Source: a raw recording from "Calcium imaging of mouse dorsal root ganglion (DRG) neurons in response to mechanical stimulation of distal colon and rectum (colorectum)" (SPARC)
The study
The authors keep the mouse distal colon and rectum (colorectum) connected to its spinal nerves and ganglia in a chamber with 32–34°C Krebs solution, stimulate the colorectum mechanically or chemically, and image whole ganglia to find which sensory neurons respond and where they lie.

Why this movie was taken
It is one of many recordings made to characterise colorectal afferents across ganglia T12 to S1; nobody chose it for what it shows, and it may be uneventful. It films the T13 ganglion of mouse 20200827 (zymosan group), live, widefield. VGLUT2 sensory neurons express GCaMP6f (brighter when calcium rises). Only a small share of a ganglion's neurons serve the colon. The stimulus, read from the file name, is probably graded distension (steps from 15 to 60 mmHg); onset times are not recorded. Left: fluorescence as deposited, reduced in size. Right: the same field aligned, showing each spot's rise over baseline relative to its surroundings (black none, white 6%), lightly smoothed. It hides field-wide changes; focus shifts, movement or debris can light it up, and rings or crescents are probably dust. 175 frames, one kept in 7 of 1225, so brief events can be missed. No time stamps (complete recordings of this series last about 30–35 s); scale not recorded.

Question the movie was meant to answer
Do any neurons in this ganglion change their calcium signal during the recording, and if so which, when and how?

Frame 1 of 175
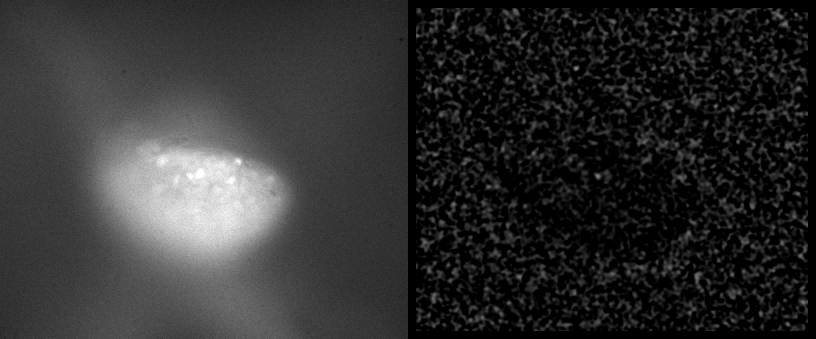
The T13 ganglion holds the cell bodies of sensory neurons whose single axons split, one branch running to peripheral tissue and the other to the spinal cord. The dim bands leaving opposite ends of the bright oval are probably its nerve and root. A small minority of these neurons should reach the colorectum, probably by the splanchnic route. When the gut wall stretches, mechanically gated channels in their endings depolarise the axon, and spikes travelling toward the cord also invade the soma, where voltage-gated calcium channels open. GCaMP6f binds that calcium and brightens within tens of milliseconds, then fades over several hundred, so a responding soma should light up alone among silent neighbours. Distension, if that is the stimulus, asks which cells fire and at what pressure; zymosan, in other work, can sensitise such afferents.

At present the ganglion looks essentially at rest. A few somata near one edge stand out against a diffuse glow from out-of-focus VGLUT2 neurons, but steady brightness may reflect high indicator expression, resting calcium or better focus, and is not evidence of firing. The change map is mostly noise; one faint, cell-sized spot lies close to the bright somata, and only later frames can show whether it is a real calcium rise.

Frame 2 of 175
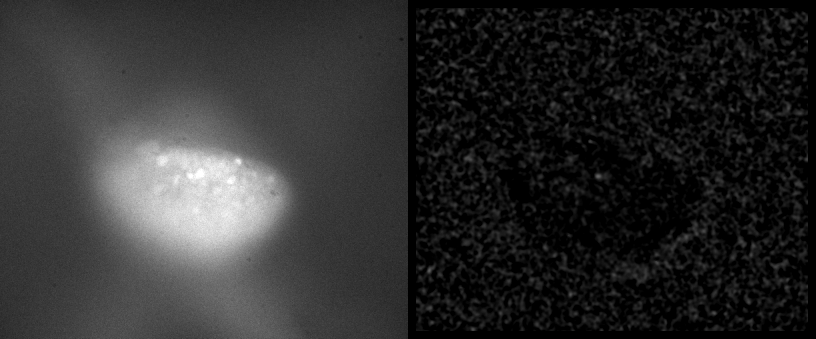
The ganglion stays essentially at rest: no soma visibly starts a new calcium rise. If this recording lasts the usual 30–35 s, only about 0.2 s has passed, enough time for GCaMP6f to brighten after a burst of spikes but too short to say whether a stimulus has begun.

The faint cell-sized spot persists on the smaller soma of the bright pair, which argues slightly against pure pixel noise, but it is weakening rather than growing. A slow decline from calcium already raised before filming would look like this, and so would a small focus change, so I would not call it a response. The ganglion has not moved relative to the dust in the light path and its somata are no crisper, so tissue movement is an unlikely cause. A weak band along part of the ganglion's margin lies in the dim glow where no soma is resolved; it more likely reflects a small change in that haze, such as bleaching or a settling lamp, than neurons firing along the border.

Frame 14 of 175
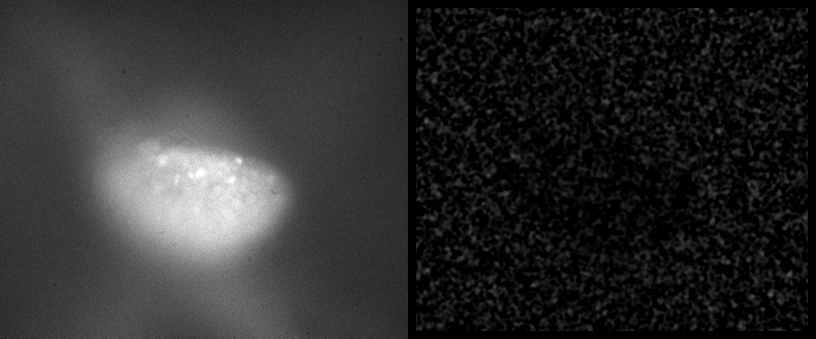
No soma starts a new calcium rise over this interval, about 2 s if the recording has the usual length, but the ganglion itself begins to move. From about frame 8 it slides, relative to dust in the light path, by roughly 0.4% of its own length and stays there. Something is pulling gently on the tissue, possibly the nerve or the attached gut, and no resolvable soma brightens with it.

The one change at a cell comes earlier and is a fall. The faint spot on the smaller soma of the bright pair sinks into the noise by about frame 4, within roughly 0.6 s, before the tissue moves. That cell loses only about 1–2% relative to its surroundings, while all the glow in the field fades by a similar amount, probably through bleaching or a settling lamp. A neuron clearing calcium from spikes fired just before filming fits, as pumps and exchangers remove it, but so would a small focus change, and nothing links this cell to the colon. Its larger neighbour is too bright for the display to show a change.

The weak band along the margin fades too, with the haze.

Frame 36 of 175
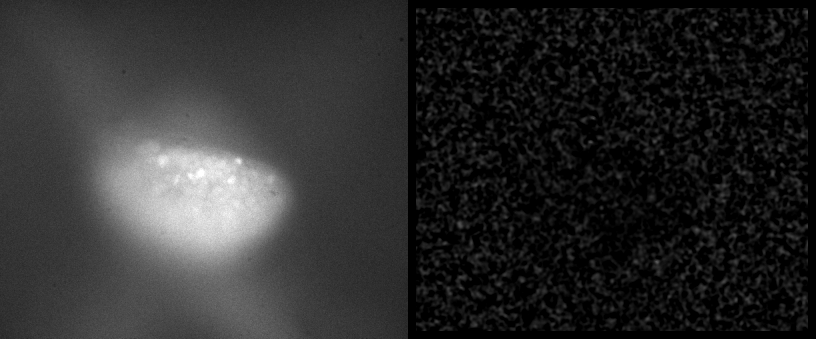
The ganglion's neurons stay quiet while the tissue relaxes: it holds its slight displacement until about frame 32, then slips most of the way back. The displacement lasted about 25 frames, or 4–5 s at the usual recording length, and both edges were sharper than passive drift would give. That resembles a brief, gentle pull that was then released, though it is far too small to name its source.

No soma starts a calcium rise during or after it, and the unsaturated bright somata near the edge hold their brightness, apart from the slow fading shared by the whole field. Steady signal fits high GCaMP6f expression or good focus better than ongoing bursts, which would probably make it fluctuate. The brightest soma is clipped in the fluorescence view, but the change map shows no rise there either.

A sustained local rise of several percent in an in-focus soma should have stood out. Single spikes, or cells deep in the haze, could still be missed. In other work, some colorectal afferents need noxious pressures and others do not respond to stretch at all (PMC6288476), so silence during a gentle pull is not surprising.

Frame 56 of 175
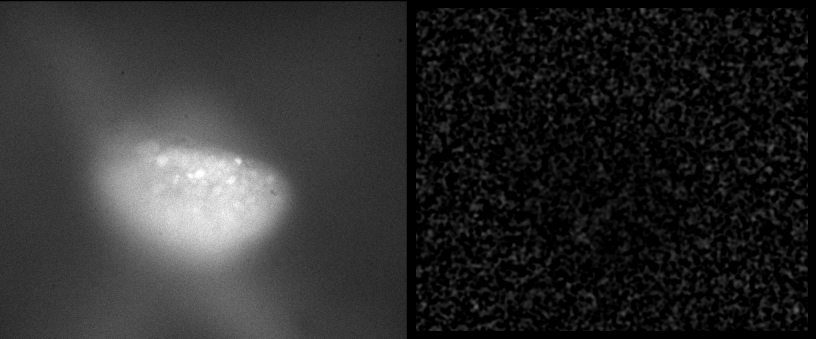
The ganglion shifts a second time, abruptly at about frames 39–40 and in the same direction as before, by roughly 0.5% of its length, and stays displaced. The pull is therefore repeating, which a single knock to the bench would not do. No sharply seen soma shows a calcium rise with it.

About 10 frames (2 s at the usual recording length) into this hold, a faint patch appears within a frame or two, deep in the hazy part of the ganglion. It is compact, roughly soma-sized once blurred, rises only about 1% over its surroundings around frames 50–53 and is weakening by frame 56. The ganglion is not moving when it appears, so movement is an unlikely cause. A brief burst in an out-of-focus neuron would look like this, because scattered light from its neighbours dilutes the signal. However, chance swings nearly as large occur elsewhere, and a drifting out-of-focus particle is possible, so I would call it a weak candidate rather than a response.

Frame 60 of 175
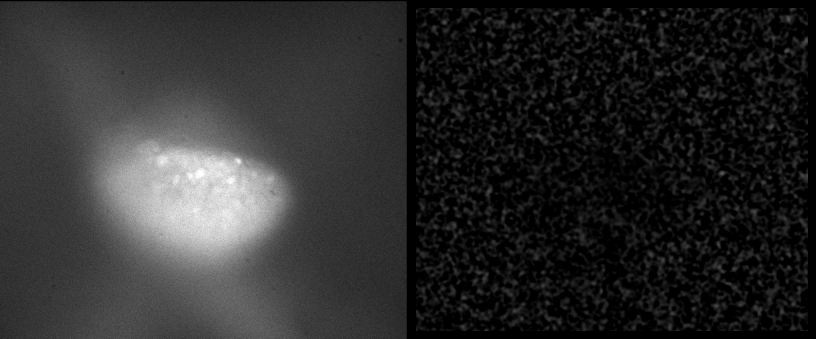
No soma begins a calcium rise over this interval, about 0.8 s at the usual recording length, and the ganglion stays in its second displaced position. The bright somata near the edge keep their brightness.

The faint patch in the hazy part of the ganglion sinks back into the grain, after lasting about 8 frames, or 1.5 s. That rules out a deep neuron in sustained discharge, which would keep calcium entering the soma and hold GCaMP6f bright for as long as the pull lasts. A short burst in a deep cell could fade like this, and so could noise or a passing particle; the tissue stayed still, so movement is the least likely cause. The strongest flicker now lies outside the ganglion, where there are no somata, which shows how little weight one such faint event can carry. So far, then, no T13 neuron can firmly be called a responder.

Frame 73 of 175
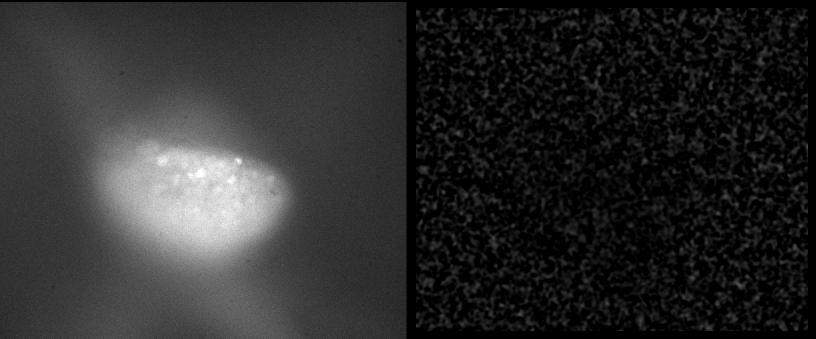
The ganglion slips back at about frame 65 and is pulled away again at frame 73, farther than before, while no soma starts a calcium rise. The pulls now show a rhythm: they begin near frames 8, 40 and 73, and the first two each lasted about 25 frames, with about 8 frames of rest between. Such regular timing points to a programmed stimulus rather than gut contraction, drift or accident. In this preparation's published protocol, distension is given as 5 s steps of 15, 30, 45 and 60 mmHg (PMC6513768), and 25 frames is about 5 s if this recording runs 35 s. The ganglion is therefore probably being tugged by graded distension of the colorectum.

If so, the sharply seen T13 somata stay silent through the first two pressures. At about 0.2 s per kept frame, an in-focus neuron firing hard should appear in successive frames at the same place; instead, the specks in the change map move from frame to frame. The patch in the haze does not clearly return. Deeper cells, diluted by their neighbours' glow, remain poorly tested.

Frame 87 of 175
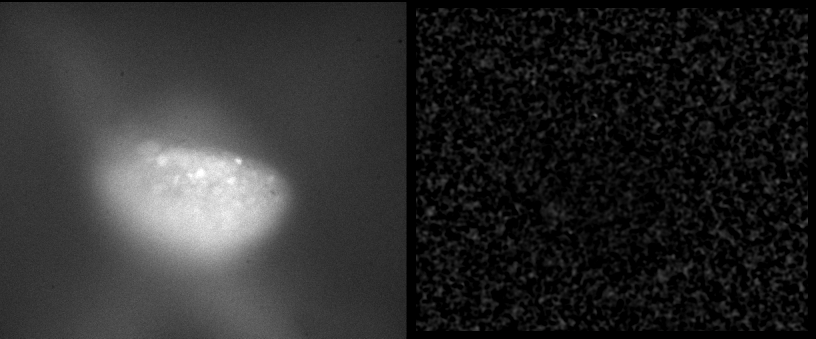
The third pull is held throughout, displacing the ganglion by roughly 0.9% of its length, almost twice the second, and still no sharply seen soma starts a calcium rise over about 2.5 s (at the usual recording length). A larger tug fits a higher distending pressure. None of the dozens of resolvable bright spots brightens with this hold by more than about 1.5%, close to the noise. The dust specks beginning to glow around the ganglion only report its displacement. In the last two frames a weak, diffuse patch starts to show in the haze, too faint to judge.

In other work, inflammatory mediators excite or recruit some colorectal afferents (PMC6288476), and zymosan can sensitise them. Although this mouse belongs to the zymosan group, the sharply seen T13 somata show neither ongoing discharge nor a clear response to the pull so far. That does not argue against sensitisation: the few colonic neurons may lie in the haze, fire too sparsely to detect, or need a still higher pressure.

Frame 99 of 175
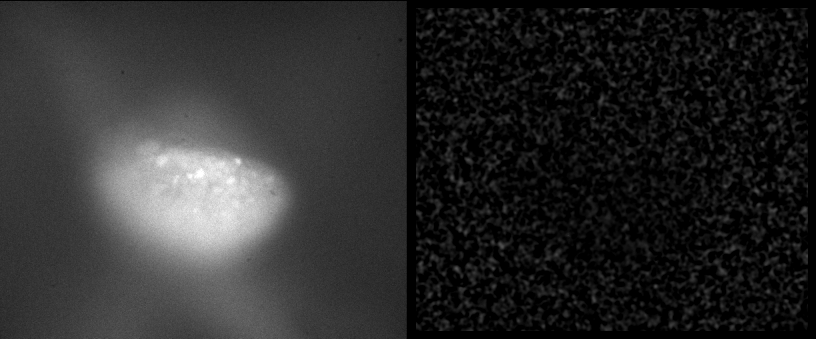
The third pull ends: the ganglion slips most of the way back at about frames 97–98, again after about 25 frames. No sharply seen soma starts a calcium rise during the end of the hold or after its release.

While the tissue is still held, the weak diffuse patch in the hazy part of the ganglion persists to about frame 91, at a different place from the one seen near frame 50. It rises only about 0.5%, lasts roughly 1 s and vanishes before the release. As before, a brief burst in a deep neuron is possible, but so is noise, and the two patches do not mark one cell responding at each pressure. A tiny speck that recurs near the ganglion and fades on release is much smaller than a soma and coincides with a dark particle, so it is displaced debris.

Sensory somata receive essentially no synaptic input, so without spikes arriving along their own axons they normally stay quiet. The reverse inference is weaker: in other work, some spikes pass the axon's branch point without fully invading the soma, so sparse traffic could leave little somatic calcium signal.

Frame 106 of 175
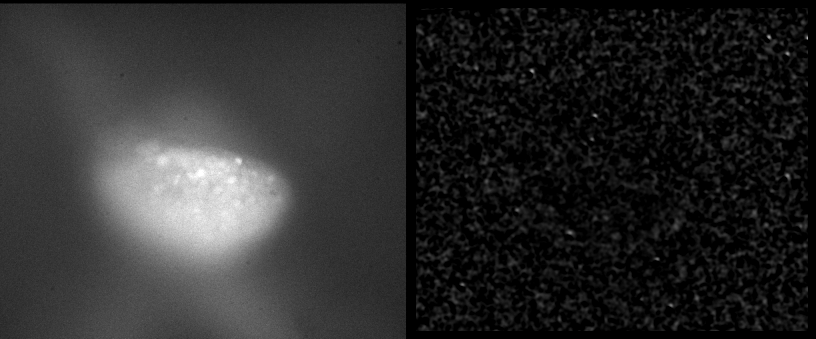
The ganglion is pulled a fourth time and much farther, but no soma shows a clear calcium rise. After resting until frame 104, the tissue shifts at frames 105–106, within about 0.4 s at the usual recording length. This comes 32 frames after the third pull began, so it keeps the earlier rhythm and already exceeds it in size, as the next and highest distension step would. The recording is stabilised on the ganglion, so the movement shows as dust specks sliding together past it. The bright somata do not soften; their contrast is, if anything, slightly higher, so focus has not been lost.

The sharp points scattered across the change map are much smaller than somata, and many lie outside the ganglion, as expected from displaced dust. A faint, diffuse patch near the ganglion's margin has no cell-like outline and appears with the movement.

A bench disturbance or bath flow would not keep such regular time. Distension is the most likely cause, though no pressure trace accompanies the movie. A real responder should appear as a compact, soma-sized spot.

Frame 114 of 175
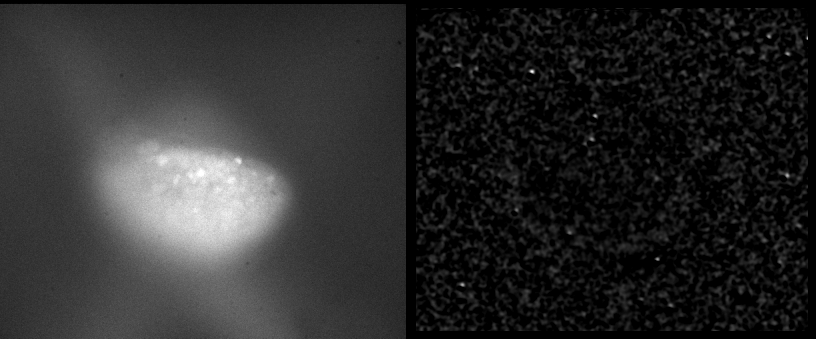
The ganglion is held in its new position, displaced by about 1.8% of its length, twice as far as in the third pull, and still no soma shows a clear calcium rise over about 1.5 s at the usual recording length. The dust specks remain lit at the same places, so the force is maintained, as during a held distension step.

The diffuse patch near the margin is now a weak, flickering arc along the ganglion's far border from the bright somata. An arc that follows the edge fits displaced or tilted tissue better than neurons firing together. If this is the highest pressure of a graded series, both low- and high-threshold stretch afferents should be driven now. The sharply seen T13 somata, whose focus is as good as before the shift, show no strong discharge, so they are probably not among the stretch-sensitive colonic cells. Deeper cells beneath the glow remain untested.

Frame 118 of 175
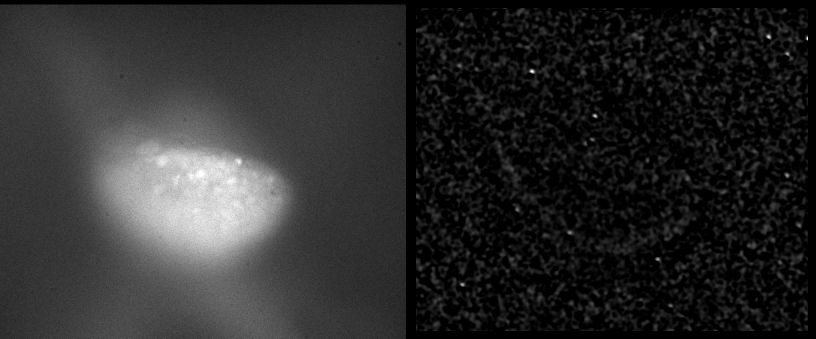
The ganglion's tissue creeps slightly farther under the held pull, and no soma shows a clear calcium rise over about 0.8 s at the usual recording length. The bright somata keep their brightness. The weak arc now runs more continuously along the border away from those cells, and a diffuse patch at the end nearer one of the nerve bands stretches out along the edge instead of tightening into a soma-sized spot.

A firing neuron should brighten within its own outline, whereas signal spreading along a margin fits a ganglion tilting or sliding through its own out-of-focus glow. The glow also falls along part of the opposite side, a loss the change map does not draw; brightening on one side paired with dimming on the other is what displacement gives, and argues against swelling or calcium rising in a row of cells. Slow creep of soft tissue under a maintained pull is expected while a distended gut keeps its tension.

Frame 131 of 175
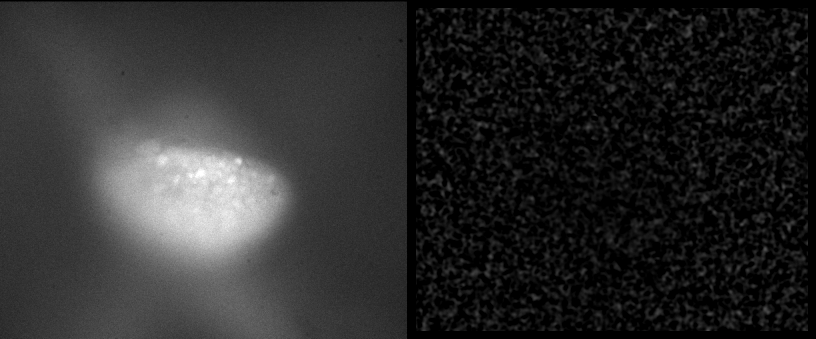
The ganglion slips back to near its resting place, and no soma is left with a calcium rise. The fourth pull is released at about frames 129–131, after 25 frames, the same length as the others: the displaced dust specks fade together and the arc along the far border goes with them. Losing the arc along with the displacement confirms that it came from moved tissue, not from neurons firing.

The tissue was held away for about 4–5 s at the usual recording length, then released within about half a second. Four pulls of equal duration and growing size, roughly 0.4, 0.5, 0.9 and 1.9% of the ganglion's length, match a graded series of four 5 s distensions (PMC6513768) and make drift, bath flow or spontaneous contraction unlikely. If that is right, no sharply seen T13 soma fired detectably at any pressure, and none kept raised calcium after the last.

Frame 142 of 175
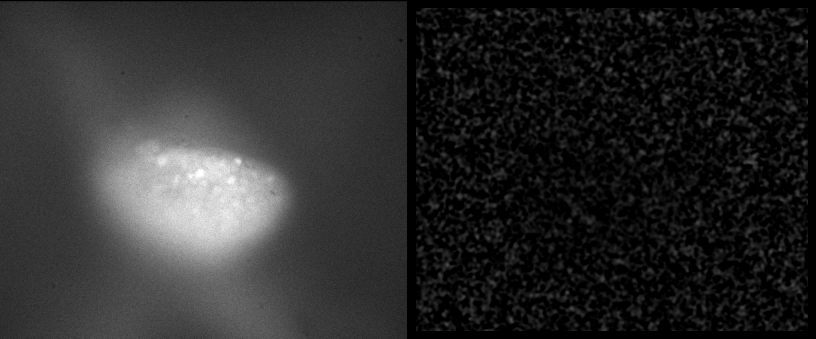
The ganglion stays quiet and in place: no soma starts a calcium rise over about 2 s (at the usual recording length), and the bright somata near the edge keep their brightness. The change map holds only flickering grain; its most noticeable cluster, in the last frame, lies outside the ganglion where there are no somata.

No fifth pull comes. The rests between the earlier pulls were about 8 frames, and this one is already longer, so the series has probably finished after four steps, as a 15–60 mmHg protocol would.

This quiet interval is informative. In a companion recording of the same ganglion, one soma that rose as the pulls grew took 2–3 s to lose half its signal after the last one ended. A similarly strong response in a sharply seen cell here should therefore still be visible, and none is. In other work, sensitised afferents can keep firing after a stimulus ends; no sharply seen T13 soma shows such after-discharge, though these cells may simply not serve the colon.

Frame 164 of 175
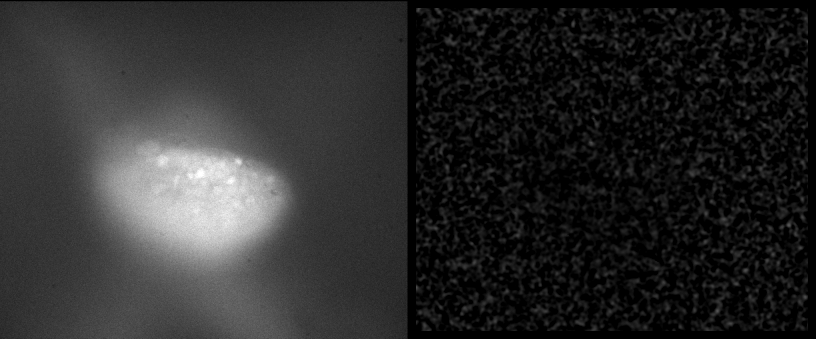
The ganglion stays quiet and in place: no soma starts a calcium rise over roughly 4 s (at the usual recording length), and no further pull arrives. The bright somata near the edge keep their brightness and contrast, so focus is steady too. Midway, a faint streak flickers along the border beside these cells, but it is barely above the grain, has no soma-like outline and is soon gone, so I would not count it as firing.

About 6–7 s have now passed since the last displacement ended. GCaMP6f signal from spikes fired then would largely have faded, so this late calm cannot show whether small responses were missed at the time. It does show that the sharply seen T13 neurons have no strong, lasting discharge after the stimulus series, as ongoing activity in inflamed tissue might have given. With only about 2 s left, little time remains for one to appear.

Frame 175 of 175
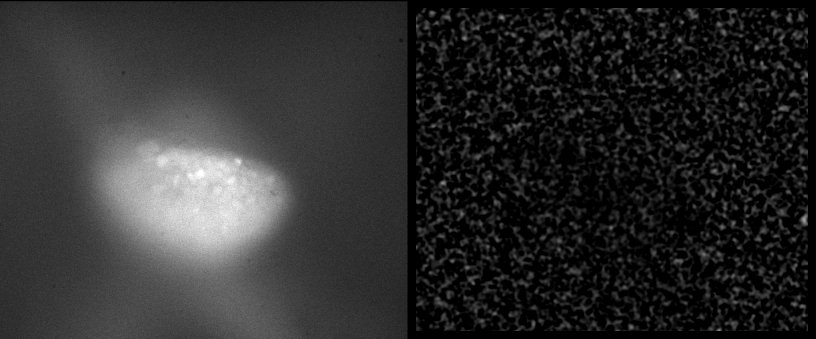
The ganglion ends the recording quiet: no soma starts a calcium rise over about the last 2 s (at the usual recording length), and the bright somata near the edge keep their brightness. The grain strengthens in the final frame, but across the whole field and least over the ganglion. Neurons firing would brighten the ganglion instead, so this is probably noise from less averaging at the movie's end.

No neuron here can firmly be called a responder. The cell-sized hints were the early dimming of the smaller soma in the bright pair and two faint, brief patches in the haze during the second and third pulls. The clear events were mechanical: four pulls of about 5 s each, growing in size, which probably report graded distension. If so, T13 was stimulated and its sharply seen somata did not respond detectably. Colonic neurons could lie in the haze, at another depth or fire too sparsely, so this silence does not show that T13 lacks colorectal afferents or that zymosan failed to sensitise them.

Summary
The T13 ganglion houses sensory neurons that normally fire when their peripheral endings are excited. Spikes invading a soma open calcium channels and brighten GCaMP6f, so a colonic afferent driven by stretch should light up alone among silent neighbours. Here the sharply seen neurons stayed quiet while the tissue was repeatedly pulled. Times assume the usual 30–35 s recording. In frames 1–4 (under 1 s) the smaller soma of a bright pair dimmed by 1–2% more than its surroundings, either clearing calcium or leaving focus. The ganglion was then displaced four times, at about frames 8–32, 40–64, 73–97 and 105–130. Each pull lasted about 25 frames (4–5 s), with about 8 frames of rest, and the pulls grew from roughly 0.4 to 0.5, 0.9 and 1.9% of the ganglion's length. This matches the four 5 s steps of 15–60 mmHg in the preparation's published protocol (PMC6513768), so the movement probably marks the stimulus. A weak arc along the margin came and went with the fourth pull and reflects moved tissue. Two faint patches in the haze, at frames 50–57 and 86–91, rose 0.5–1% for 1–1.5 s during the second and third pulls. From frame 131 the ganglion was quiet and in place.

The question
No neuron shows a convincing calcium rise. None of the resolvable bright somata rises by more than about 1.6% with the third or fourth pull, and the largest such values lie at dust or the ganglion's edge. The same measurement finds a 10–18% rise in a companion recording of this ganglion (Lyr1): one soma begins in the second pull, climbs through the third, holds in the fourth and decays over several seconds. At that cell's place this movie stays flat, perhaps because the focus differs or the cell did not fire in this run. The two haze patches are weak candidates only; comparable chance swings occur elsewhere, and neither recurs at each pull. The movie answers partly: probably stimulated, the sharply seen T13 somata show no strong discharge at any step. It cannot exclude sparse firing, brief events between kept frames or responses deep in the haze, and the stimulus itself is inferred, not recorded.

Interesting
1. The ganglion's movement appears to record the stimulus. The companion recording steps at the same frames, L6 and T13 recordings from other mice show the same rhythm with other start times, and a mucosal-shear recording does not. High confidence in the rhythm, fairly high in distension as its cause. Test: align each recording with the pressure trace. Muscle contraction is less likely, since the published bath already contains nifedipine (PMC6513768). Because traction might itself excite axons, repeat with the nerve mechanically fixed.

2. One deep patch appeared about 2 s into the second pull and another in the third. They may be brief bursts in out-of-focus neurons. Low confidence. Test: trace both places in all 1225 frames, and refocus there while repeating the steps.

3. One soma dimmed at the start while the tissue was still. It may have fired just before filming. Low confidence. Test: trace it against adjacent somata, record a longer baseline, and block nerve conduction with lidocaine.

4. The brightest somata cluster near one edge and stay steadily bright. They could differ in GCaMP6f expression or resting calcium, or simply lie in focus; I favour focus, with moderate confidence. Test: take a focal stack, compare with a calcium-independent label, and trace colonic neurons retrogradely.

